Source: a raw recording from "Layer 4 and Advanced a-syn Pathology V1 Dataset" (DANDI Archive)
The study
Alpha-synuclein preformed fibrils, which seed Lewy-like aggregates, were injected into mouse primary visual cortex (V1), and neuronal calcium was imaged there in vivo, in layer 4 at 3-6 months and in another mouse line at a more advanced stage. The file does not say whether this mouse received fibrils or was a control.

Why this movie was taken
One of many recordings collected to follow V1 activity after injection; not chosen for its content, so it may be uneventful. It is a visual stimulation run ("DG", read as drifting gratings) at 6 months in a live Scnn1a-Cre:GCaMP8s mouse; stimulus times are not stored. Two-photon imaging of GCaMP8s, mainly in layer 4 excitatory neurons: brighter when they fire; aggregates are not labelled. Left: fluorescence, fixed contrast. Right: same field, dF/F above each pixel's 30th percentile, black 0% to white +110%; fine speckle is noise, embossed edges are tissue motion. 150 frames, 0-59.6 s, excerpted from a longer run; four 10 Hz raw frames averaged per frame (0.4 s), so brief events are blurred. Rigidly aligned (largest shift 1 px), smoothed; bleaching not corrected. Scale not recorded; orientation may be rotated or mirrored.

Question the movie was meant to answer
Which cells change in fluorescence during the run, when, and are the changes isolated or shared across the field?

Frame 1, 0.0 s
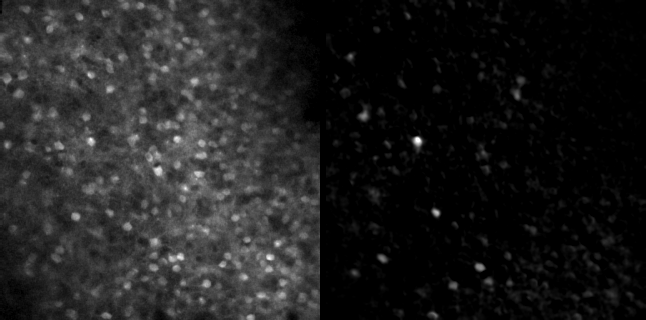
These are mostly layer 4 excitatory neurons of mouse V1, the main cortical target of visual input from the thalamus. Each spike opens voltage-gated calcium channels, and GCaMP8s brightens as it binds the incoming calcium, then dims as pumps and exchangers clear it. In healthy mouse V1, many such cells prefer particular grating orientations or directions, so a drifting grating should recruit subsets, while arousal or locomotion can shift many cells together. The run tests how this population fires six months after the V1 injection. If this mouse received fibrils, seeded alpha-synuclein could have altered synapses or excitability, but no aggregates are labelled, so one recording cannot show that.

At this moment activity is sparse. Scores of somata express the sensor amid a haze of labelled neuropil, yet only about ten stand clearly above their own baseline. The strongest lies left of centre, with a few moderately active cells scattered below it and toward the lower edge, separated by quiet neighbours. Several somata bright in raw fluorescence show little dF/F, so their brightness probably reflects expression or a steadily high calcium level. Most other signals are near noise. Whether a grating is on is unknown.

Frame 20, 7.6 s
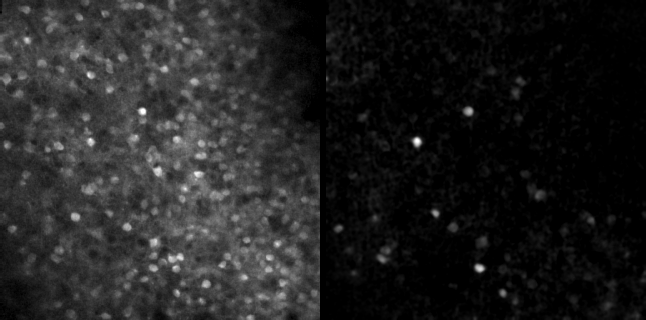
The network turned over cell by cell while signal in the neuropil, the mesh of labelled dendrites and axons, rose and fell several times across the field. A small rise at 0.4 s gave way to a deep low at 2.0 s. The largest rise built from 2.4 s, peaked about 14% above baseline at 4.0 s and was almost gone by 4.4 s. A third, weaker one came at 6.0-6.8 s. Many soma-sized spots stayed dark at 4.0 s, which argues against a uniform brightness change. Volleys of common input are plausible, perhaps from gratings or arousal shifts, though small focus shifts could contribute.

Individual neurons kept their own timing. The strongest cell stayed elevated in every frame, suggesting repeated firing. Cells at the left and lower left peaked around 3.6-4.0 s and then dimmed, as expected when calcium is cleared. At 6.0 s a neuron up and to the right of the strongest cell, dark at 4.0 s, switched on within one frame, as a lower cell and a lower-left one regained strength with the weak neuropil rise; the first was still active at 7.6 s. That joint onset fits a shared drive reaching only some cells, whether through differing tuning or spontaneous firing; without stimulus times, neither can be assigned.

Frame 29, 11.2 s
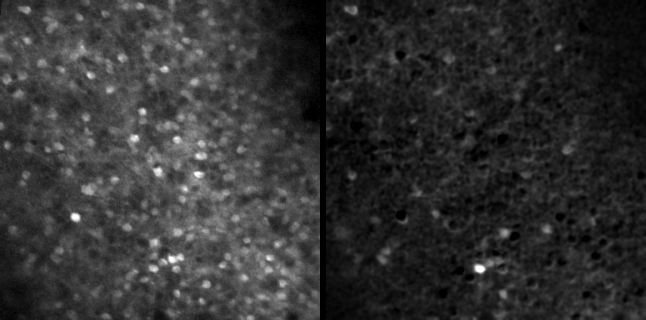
The active set changed hands, then a larger shared rise arrived. The long-active strongest neuron weakened after 8.8 s and was near baseline by 11.2 s, while its partner up and to the right faded sooner, suggesting that firing slowed and calcium was cleared. A brief field-wide dip at 9.6 s may be optical, but the strongest cell stayed dim after the field recovered. A right-hand neuron rose at 8.0 s, and a cell above the persistent lower neuron joined by 10.0 s; both were active at 11.2 s.

Between 10.4 and 11.2 s, neuropil calcium signal climbed to about 18% above baseline, while the lower neuron became the strongest cell. Many somata stayed dark. One of them, in the lower left, was nonetheless brightening strongly in raw fluorescence, by about half between 7.6 and 11.2 s, probably because it began firing persistently. Its reference baseline is therefore already high, and other bright dark-spot cells may be similar. As at 4.0 s, shared input from a grating or arousal is plausible, but a few crescent-edged somata suggest some tissue movement contributed.

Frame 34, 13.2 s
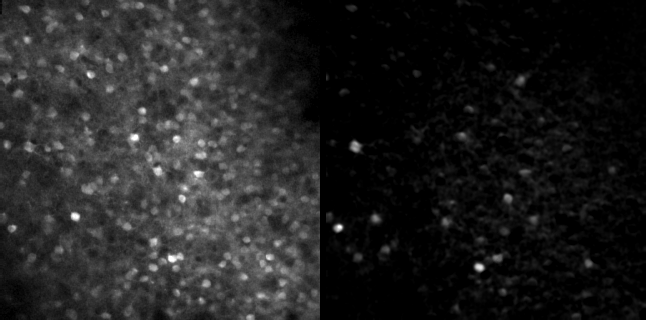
The shared rise drained away and left scattered neurons firing on their own schedules. Neuropil calcium signal fell from 11.6 s and was nearly gone across the upper left by 13.2 s, lingering weakly toward the right, as expected if common input ended and calcium was cleared. The dark somata vanished with it, supporting the view that they stood out only against the raised neuropil.

As the neuropil faded, several upper somata were weakly active between 11.6 and 12.8 s, then dimmed. A lower-left neuron switched on by 12.0 s and stayed bright, suggesting repeated firing. A left-hand neuron, faint at 12.8 s, jumped by 13.2 s, probably a short burst, as a central cell and another near the lower-left neuron also rose. The lower neuron remained strong but weakened at the end, while its upper neighbour and the right-hand neuron faded. This turnover fits differently tuned cells following a changing grating, or spontaneous firing.

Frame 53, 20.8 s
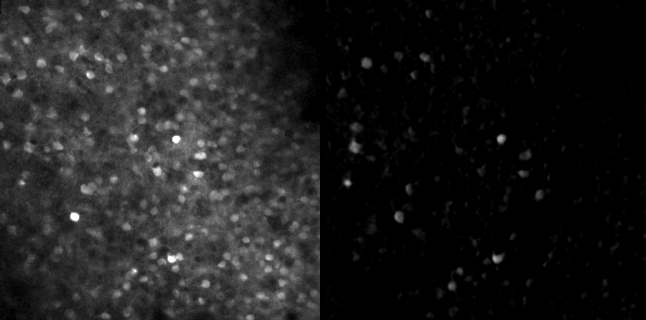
Individual neurons kept changing over while weak shared rises came and went. Neuropil calcium signal rose about 10% at 13.6, 15.2, 18.0-18.8 and 20.0 s, dropped sharply at 14.8 and 17.6 s, and was again low by 20.8 s. These repeated swings could reflect common input, though crescent-edged somata suggest that slight movement contributed.

The lower-left neuron fell silent by 14.8 s. A neuron right of centre flared at 14.4 s and decayed over the next few seconds, fitting a short burst followed by calcium clearance. The lower neuron was nearly off by 16.8 s, but its upper neighbour peaked near 15.6 s and stayed active. Two lower-left neurons became active in dF/F from 15.2 s: the one already very bright in raw fluorescence, and its upper-right neighbour. The first held its signal, while the neighbour lapsed around 17 s and recovered, so they were only loosely coupled. The cell that had led at the start stayed silent.

A neuron just above centre switched on by 16.4 s and remained active, probably through repeated firing. Two upper-left neurons jumped together at 18.0 s, along with the shared rise; one dimmed by 19.6 s, the other only by 20.8 s. Common drive, shared tuning or chance could explain their joint onset.

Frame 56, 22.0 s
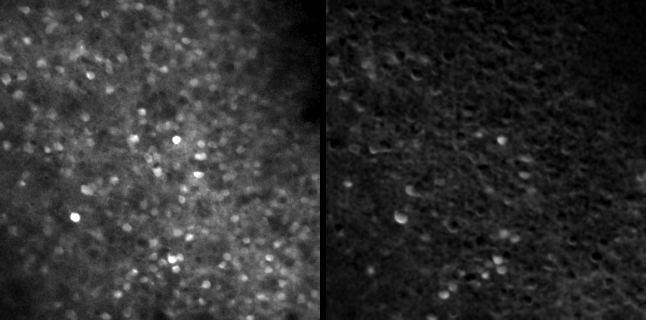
A further shared rise began while a local group of lower neurons became active. Neuropil calcium signal was near baseline at 21.2 s but spread across the field by 21.6 s, when most active somata still looked round. By 22.0 s it was about 16% above baseline and embossed edges ran the same way around many cells, so the tissue had shifted slightly. Because the rise came first, common input remains plausible, perhaps a grating or an arousal shift with body movement, although a focus shift could also contribute. Tissue motion now makes weak cell signals unreliable.

Before this rise, an upper-left neuron and two left-hand neurons had dimmed by 21.2 s, and one right of centre decayed by 21.6 s, as expected when calcium is cleared. The lower-left neuron that is very bright in raw fluorescence stayed active. A neuron above the persistently active lower cell rose at 21.2 s; by 22.0 s its neighbour and a cell just below that lower cell had joined, probably through new firing, since each filled a whole soma.

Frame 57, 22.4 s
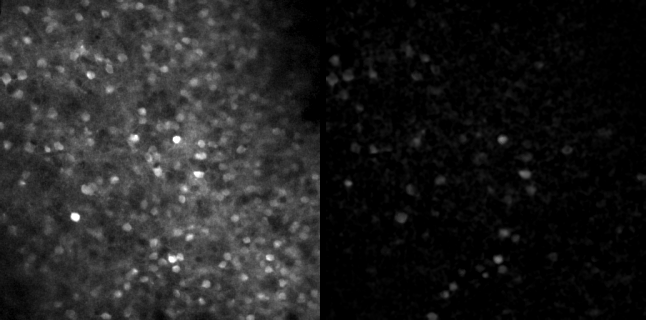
The shared rise collapsed within one 0.4 s frame, leaving only individually active neurons. Neuropil calcium signal fell from about 16% to 1% above baseline, and the embossed edges vanished with it. That is fast, but GCaMP8s can follow it: in mouse V1 its signal falls by half in a median of 0.14 s once a grating ends (PMC10060165). The speed therefore does not separate an abrupt end of common input from a focus change. The image shift at 22.0 s shows that movement accompanied the rise, but a sideways shift alone would emboss edges, not brighten the whole neuropil.

The lower group survives as dimmer, round somata: the persistently active cell remains strong, with the pair above it and the cell below still visible, supporting real firing. The neuron just above centre and one right of centre also persist. The lower-left cell that is very bright in raw fluorescence is now a weak, full soma, so motion probably inflated its crescent at 22.0 s. Several upper-left neurons are faintly but distinctly active together, possibly sharing input or tuning; one frame cannot show that.

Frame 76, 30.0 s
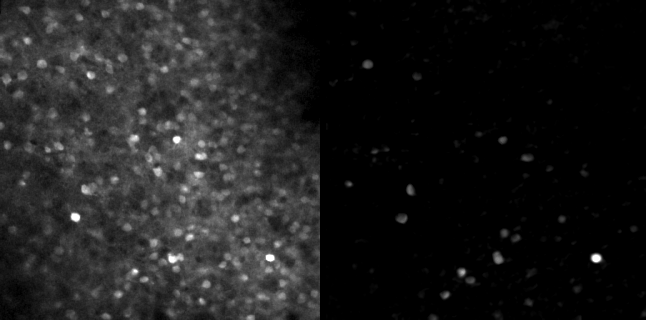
A neuron at the lower right entered sustained, strong activity as shared rises passed around it. It was weakly active at 23.6 s, reached the display ceiling by 24.8 s and remained there at 30.0 s. GCaMP8s normally dims within about a second after firing stops, so calcium was probably renewed by repeated spiking; the ceiling hides any change in rate.

Just before this, neuropil calcium signal rose across the whole field at 24.0-24.4 s, to about 17% above baseline and with embossed edges, so movement accompanied it. At 24.8 s the rest of the field had fallen, but the lower-right neuropil stayed raised and two neurons there brightened, then faded over several seconds. This lingering regional signal fits local input, although uneven focus change remains possible. Weaker rises followed from 26.0 s, and a broader one at 27.6 s again carried embossed edges.

Elsewhere, an upper-left neuron peaked at 23.6 s and decayed, and a right-of-centre cell flared at 27.6 s then dimmed. The lower-left cell that is very bright in raw fluorescence and its upper-right neighbour were active together from about 27 s. By 30.0 s the neuropil signal had vanished but scattered somata persisted, showing cell-specific activity outlasting the shared signal.

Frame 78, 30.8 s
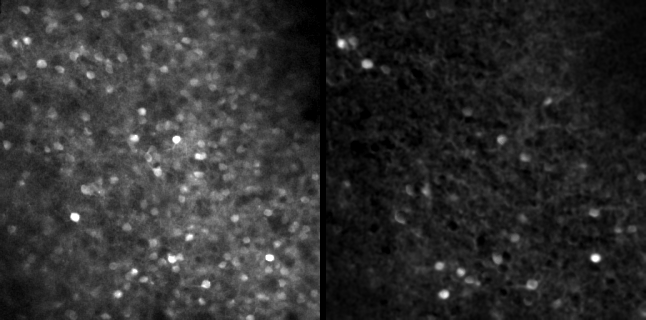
A shared rise arrived abruptly, together with a new set of active neurons. Through 30.4 s only scattered somata were active. By 30.8 s calcium signal had spread through the neuropil, jumping about 20% in one frame, with many somata left as dark spots, much as in the 4.0 s rise. Thalamic or recurrent input, perhaps from a grating or arousal, could produce this. Thin processes also appeared beside a few somata, including one newly bright lower neuron, as expected if dendrites filled with calcium. However, the lower-left cell that is very bright in raw fluorescence became a crescent, so a small tissue or focus shift probably contributed, and could itself have brought those processes into view.

Several recruited neurons brightened across their whole somata, which favours real firing: one near the upper-left edge, one among the lower neurons and one above the lower-right neuron. Two others, in the upper left and at the bottom, were already strengthening at 30.4 s. The lower-right neuron stayed strong, while the persistent lower neuron and one of the pair above it failed to rise with the field, so somatic activity did not simply follow the shared rise.

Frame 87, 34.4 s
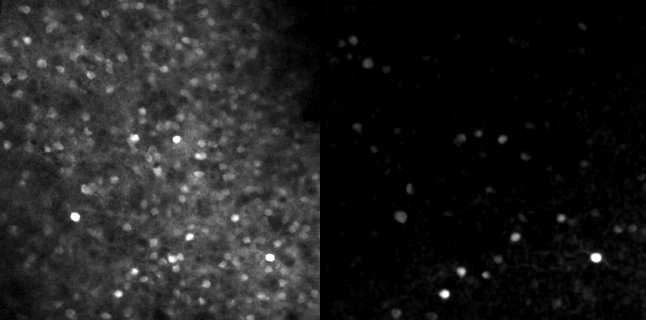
The shared rise peaked and drained while neurons fired in staggered order. Neuropil calcium signal was strongest at 31.6 s, about 19% above baseline, still raised at 32.0 s and down to 5% by 32.4 s. Its main fall was therefore as quick as earlier ones, within reach of calcium clearance, while embossed edges at 31.2 s show that motion contributed to the peak. A weaker rise, strongest at the lower right, followed at 33.2-33.6 s. By 34.4 s only faint signal and thin processes remained near the still-strong lower-right neuron, perhaps active dendrites or axons.

In the upper-left group, one neuron led at 30.8 s, the cell below peaked at 31.2-31.6 s and its neighbour at 32.0 s. A thin process between the last two, probably a dendrite, was visible at 31.2 and 32.0 s; it does not prove they are connected. The neuron just above centre strengthened by 32.8 s, as a lower right-of-centre cell switched on; both had dimmed by 34.4 s. The lower-left cell that is very bright in raw fluorescence went from crescent to full soma as motion eased, supporting real activity. The bottom neuron remained strong, probably through repeated spiking.

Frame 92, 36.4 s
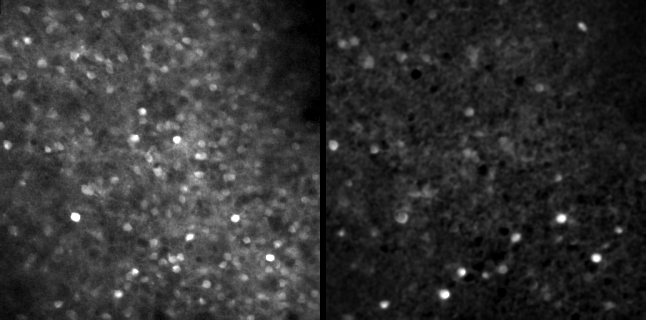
Another shared rise built gradually, spreading unevenly while a new set of neurons fired. The neuropil was below baseline at 34.8 s, gained calcium signal mostly across the upper field by 35.2-35.6 s, and was raised almost everywhere by 36.4 s, when it reached about 20%. This stepwise build over some 1.6 s, with little embossing, fits accumulating common input, from a grating or arousal. The upper lead could reflect regional input or a tilted focus shift. Sharp dark somata again failed to share the rise.

An upper neuron switched on at 35.2 s and dimmed by 36.4 s, suggesting a short burst. A neuron below it and one at the left edge joined by 35.6 s and stayed active. At 36.4 s, the neuron above the lower-right cell jumped sharply, as cells at the upper right and bottom left switched on. The bottom neuron stayed strong throughout, whereas the lower-right cell weakened, probably through slower firing. The lower-left cell that is very bright in raw fluorescence became rim-like, so slight tissue movement may contribute.

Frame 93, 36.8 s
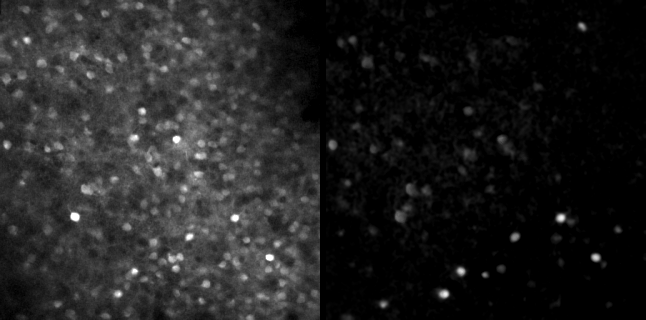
The shared rise collapsed within one 0.4 s frame, leaving individually active neurons and only a faint residue of neuropil calcium signal, mostly in the central and upper-left field. Neuropil signal fell from about 20% to 1% above baseline, still higher than in the trough before the rise, which the display clips to black. Relative to that trough, roughly a third of the rise remained. This matches a signal halving about every quarter of a second, within the range reported for GCaMP8s in V1 once a grating ends (PMC10060165). An abrupt stop of shared input followed by clearance is therefore a sufficient explanation. The lower-left cell that is very bright in raw fluorescence, and the pair above it, changed from rims to fuller, still lopsided somata, so the tissue did shift slightly.

The neuron above the lower-right cell and the one at the upper right stayed bright as the background vanished, supporting real firing at their 36.4 s onset. The bottom neuron and its upper neighbour also stayed strong, probably through continued spiking, whereas the left-edge and bottom-left cells dimmed. A soma right of centre now stands out clearly, but its gain is too small to separate from motion.

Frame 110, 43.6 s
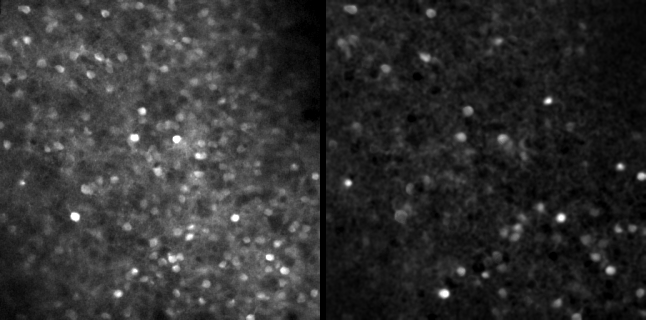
The population passed through a quiet trough, then neurons and neuropil came back in a run of shared rises. Cells dimmed steadily from 36.8 to 38.0 s, most by half or more, as expected when firing slows and calcium is cleared. At 38.4-38.8 s the bottom neuron revived and the upper-left neuropil rose with several left-hand somata; at 39.6 s a field-wide rise of about 13% followed, with embossed edges.

A neuron near the centre switched on at 38.4 s, strengthened at 40.0 s and was at the display ceiling by 40.4 s; at 41.2 s thin processes radiated from its soma. These are probably dendrites, where back-propagating spikes can open calcium channels. By 42.4 s they had faded while the soma stayed bright, as expected if thin dendrites clear calcium faster, though motion at 41.2 s may have helped reveal them. A left-edge neuron and a left-hand one flared alongside it at 40-41 s, then decayed.

The neuropil rose again at 41.2 s with embossing, ebbed at 41.6 s, then climbed to about 17% by 43.6 s with little embossing, favouring common input for the later phase. Small left, upper-right and right-edge neurons that switched on by 42.4 s stayed active, as did the reactivated cell above the lower-right neuron.

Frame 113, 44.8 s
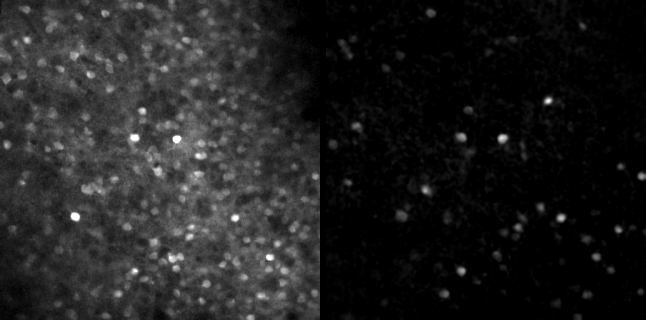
The shared rise collapsed between 44.4 and 44.8 s, exposing neurons that kept firing without it. Neuropil calcium signal peaked about 20% above baseline at 44.0 s, was still raised at 44.4 s, then fell almost to baseline in one frame. A drop this quick is within reach of GCaMP8s once input stops, so it does not by itself point to movement. Embossed edges at 44.0 s do show a small tissue shift, leaving common input and movement both possible for the peak.

A neuron left of centre became a bright, full soma by 44.4 s and stayed active at 44.8 s, favouring real firing. Thin extensions beside it, probably dendrites, had largely faded by then, through calcium clearance or a focus change. Its lower-left neighbour passed from crescent to full soma and also persisted. The neuron just above centre strengthened and the upper-right cell stayed bright, probably through repeated spiking. The bottom neuron and the small left-hand neuron dimmed before the collapse, as expected when firing slows, though motion may have contributed.

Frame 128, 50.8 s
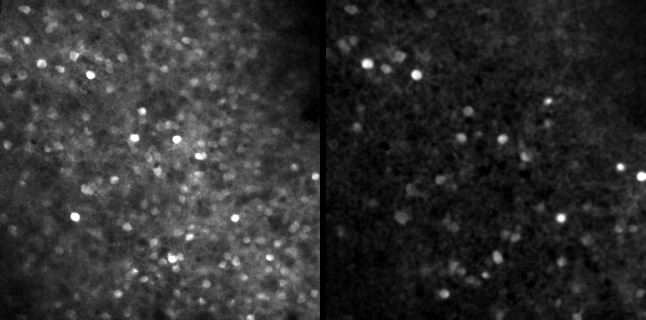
The population passed through another trough, then re-formed as a new, staggered set of active neurons during several shared rises. By 45.6 s the neuropil was about 10% below its reference level and most somata had dimmed over two or three frames, which fits ebbing activity and calcium clearance, though a focus change could have added to it.

At 46.0 s the neuropil jumped briefly with embossed edges, and the near-central neuron flared; by 46.4-46.8 s it stayed bright over dark neuropil, alongside a left-edge pair. The pair faded by 49.6 s and the near-central neuron more slowly, fitting firing bouts followed by calcium clearance. A right-hand neuron switched on at 47.2 s and stayed bright, probably through repeated spiking. Its right-edge neighbour strengthened only at 49.2 s and again at 50.8 s, so their firing was not locked together. A neuron below and right of centre recovered from 48.8 s, and two upper-left cells peaked together at 50.8 s after separate onsets.

Neuropil signal rose about 15% at 47.2-47.6 s and again at 48.8-49.2 s, both with embossing, ebbed at 49.6 s, then returned by 50.4 s, weakest in the lower left by 50.8 s. Common input is plausible for these repeated rises, with some movement mixed in.

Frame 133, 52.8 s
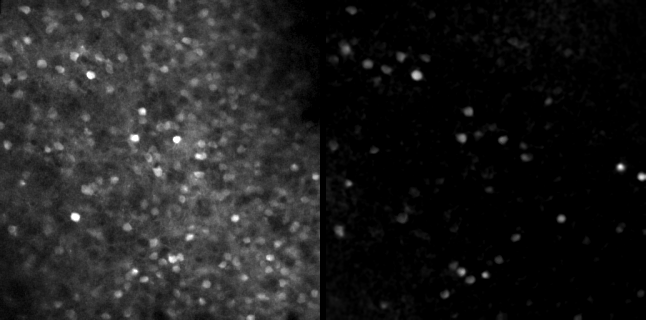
The shared rise peaked and drained, while individual neurons kept their own timing. Neuropil calcium signal, already raised over most of the field, climbed to about 22% above baseline by 51.6 s, with dark somata standing out again. It then halved by 52.0 s, most at the lower right, and was nearly absent by 52.8 s. This uneven, roughly one-second decline leaves room for calcium clearance after common input, but rim-like somata at the peak suggest that slight movement or a tilted focus change also contributed.

A neuron at the upper-left edge flared at 51.2 s, before the peak, and dimmed by 52.4 s, fitting a short burst. Of the two upper-left cells, one faded after 51.6 s while the other stayed bright, so they were only loosely coupled. The right-hand pair also persisted, probably through repeated spiking, whereas the neuron below and right of centre weakened. A neuron just left of centre brightened at 52.8 s as the neuropil emptied, favouring renewed firing of its own.

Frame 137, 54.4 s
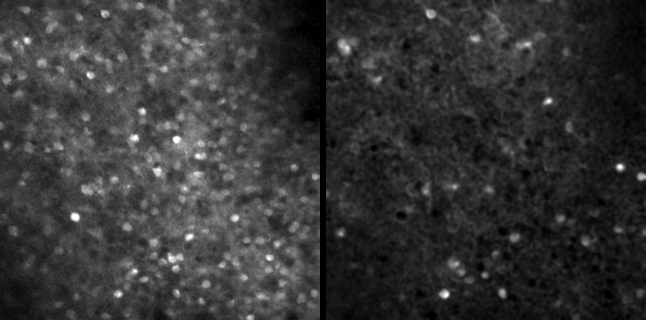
A new shared rise began while the active population changed over. The field was nearly silent at 53.2 s apart from scattered somata; neuropil calcium signal then returned mainly in the upper field at 54.0 s and jumped almost everywhere by 54.4 s, to about 23% above baseline. Common input could build this way, but thin processes and rim-like somata appeared in the last 0.4 s, so a small focus change may contribute. The central active cells kept roughly the dF/F they had before; they disappeared because the neuropil around them rose to match, not because they stopped together. The upper-left neuron that had stayed bright was fading steadily from 52.8 s, as expected when firing slows and calcium is cleared.

Some recruitment is more convincing. The bottom neuron strengthened at 54.0 s, while its surroundings were still dark, and a neuron in the upper right grew from 53.6 to 54.4 s, favouring real firing. One right-hand neuron stayed bright throughout, probably through repeated spiking. The upper-left edge cell and others that jumped only at 54.4 s remain ambiguous. A soma very bright in raw fluorescence became dark, fitting a high reference baseline.

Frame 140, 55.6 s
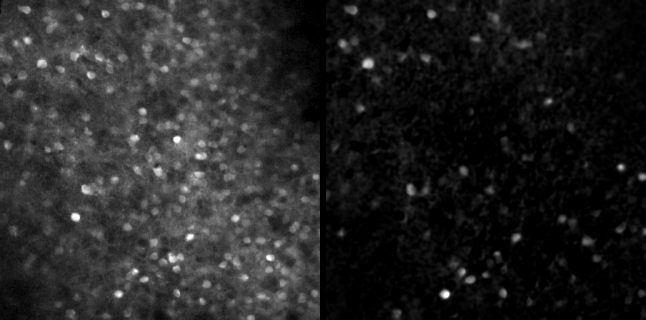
The shared rise drained over about a second, exposing neurons that began or kept firing as it faded. Neuropil calcium signal was still raised at 54.8 s, weaker by 55.2 s and almost gone by 55.6 s. This graded decline leaves room for calcium clearance after common input, but rim-like somata at 54.8 s show that tissue or focus movement contributed.

An upper-left neuron, faint at 54.8 s, became a bright, full soma by 55.2 s and held, while one at the upper-left corner strengthened through 55.6 s; brightening against a falling background favours real firing, although restored focus could help. Left of centre, a crescent became a full soma as its right-hand neighbour dimmed, so part of that exchange may be movement. A cell above and to their right also filled in and persisted. The upper-left edge cell peaked at 54.8 s and decayed, fitting a short burst, whereas the bottom neuron stayed strong, probably through repeated spiking.

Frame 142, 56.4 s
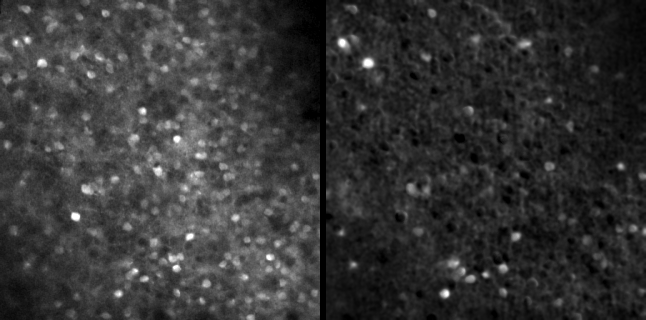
Another shared rise built over two frames as another set of neurons became active. Neuropil calcium signal, low at 55.6 s, was clearly raised by 56.0 s, by about 14%, and reached about 21% across the field by 56.4 s. This stepwise build is compatible with common input from a grating or arousal, but rim-like somata point to some movement. Somata very bright in raw fluorescence again stayed dark, fitting high reference baselines.

The upper-left edge cell, weaker at 56.0 s, flared far above the neuropil by 56.4 s, fitting a new burst. In the lower group, one neuron appeared at 56.0 s and strengthened, as a cell to its left also brightened. A soma right of centre filled in only at 56.4 s, as did a small lower-left one; these smaller gains are less certain. A central cell faded into the background, as expected if firing slowed, whereas the bright upper-left neuron and bottom neuron persisted, probably through repeated spiking.

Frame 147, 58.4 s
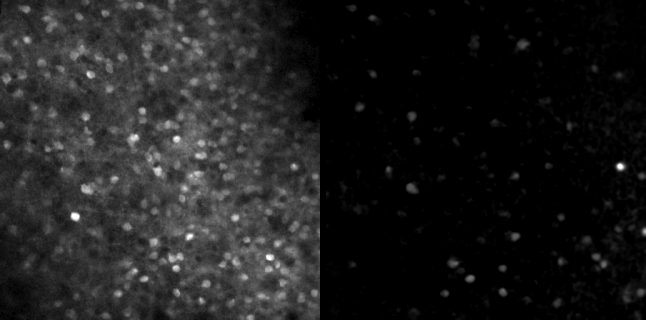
The shared rise peaked and partly drained, then most signal vanished while one right-hand neuron stayed bright. Neuropil calcium signal was strongest at 56.8 s, about 23% above baseline, and weaker by 57.2-57.6 s, a graded decline that allows for calcium clearance. It lingered at the lower right and rose again there at 58.0 s with embossing, then fell below baseline in one frame. Several active somata lost about half their signal with it, which ending input and clearance could produce; because the right-hand neuron hardly changed, the whole image did not simply dim, though a small focus change could still contribute.

Before that fall, the active set turned over. The upper-left edge cell and its bright neighbour decayed from 56.4 s, fitting calcium clearance after firing. A cell below them peaked around 56.8-57.2 s, and another beside the neighbour appeared at 57.2 s. A neuron farther toward the centre filled in by 57.6 s against falling neuropil, favouring real firing. In the lower group, one cell peaked at 56.8 s and the bottom neuron weakened. The right-hand neuron strengthened by 57.2 s and held, probably through repeated spiking.

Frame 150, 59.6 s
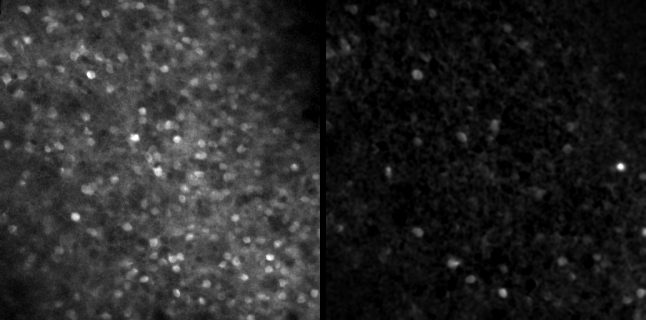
The population stayed near baseline for almost a second, then a few neurons switched on just before a weak shared rise. From 58.4 to 58.8 s most remaining somata dimmed further, including two left of centre, as expected when calcium is cleared, though a focus change may have deepened this lull.

An upper-left neuron and one in the lower left lit up at 59.2 s, while the neuropil was still dark, and strengthened at 59.6 s, favouring real firing. A cell near the bottom edge, to the right of the earlier bottom neuron, also recovered, whereas that earlier bottom neuron stayed off. The right-hand neuron stayed bright throughout, probably through repeated spiking, but its neighbour at the edge faded to a weak signal. At 59.6 s neuropil calcium signal returned faintly across the field as a central neuron brightened; common input is possible, but the excerpt ends before its decay. Several lower-right somata stayed dark, fitting high reference baselines.

Over the run, then, individually timed firing is well supported. The shared rises are frequent and favour a 4 s spacing, which points to a visual contribution, while focus and tissue movement still confound individual rises.

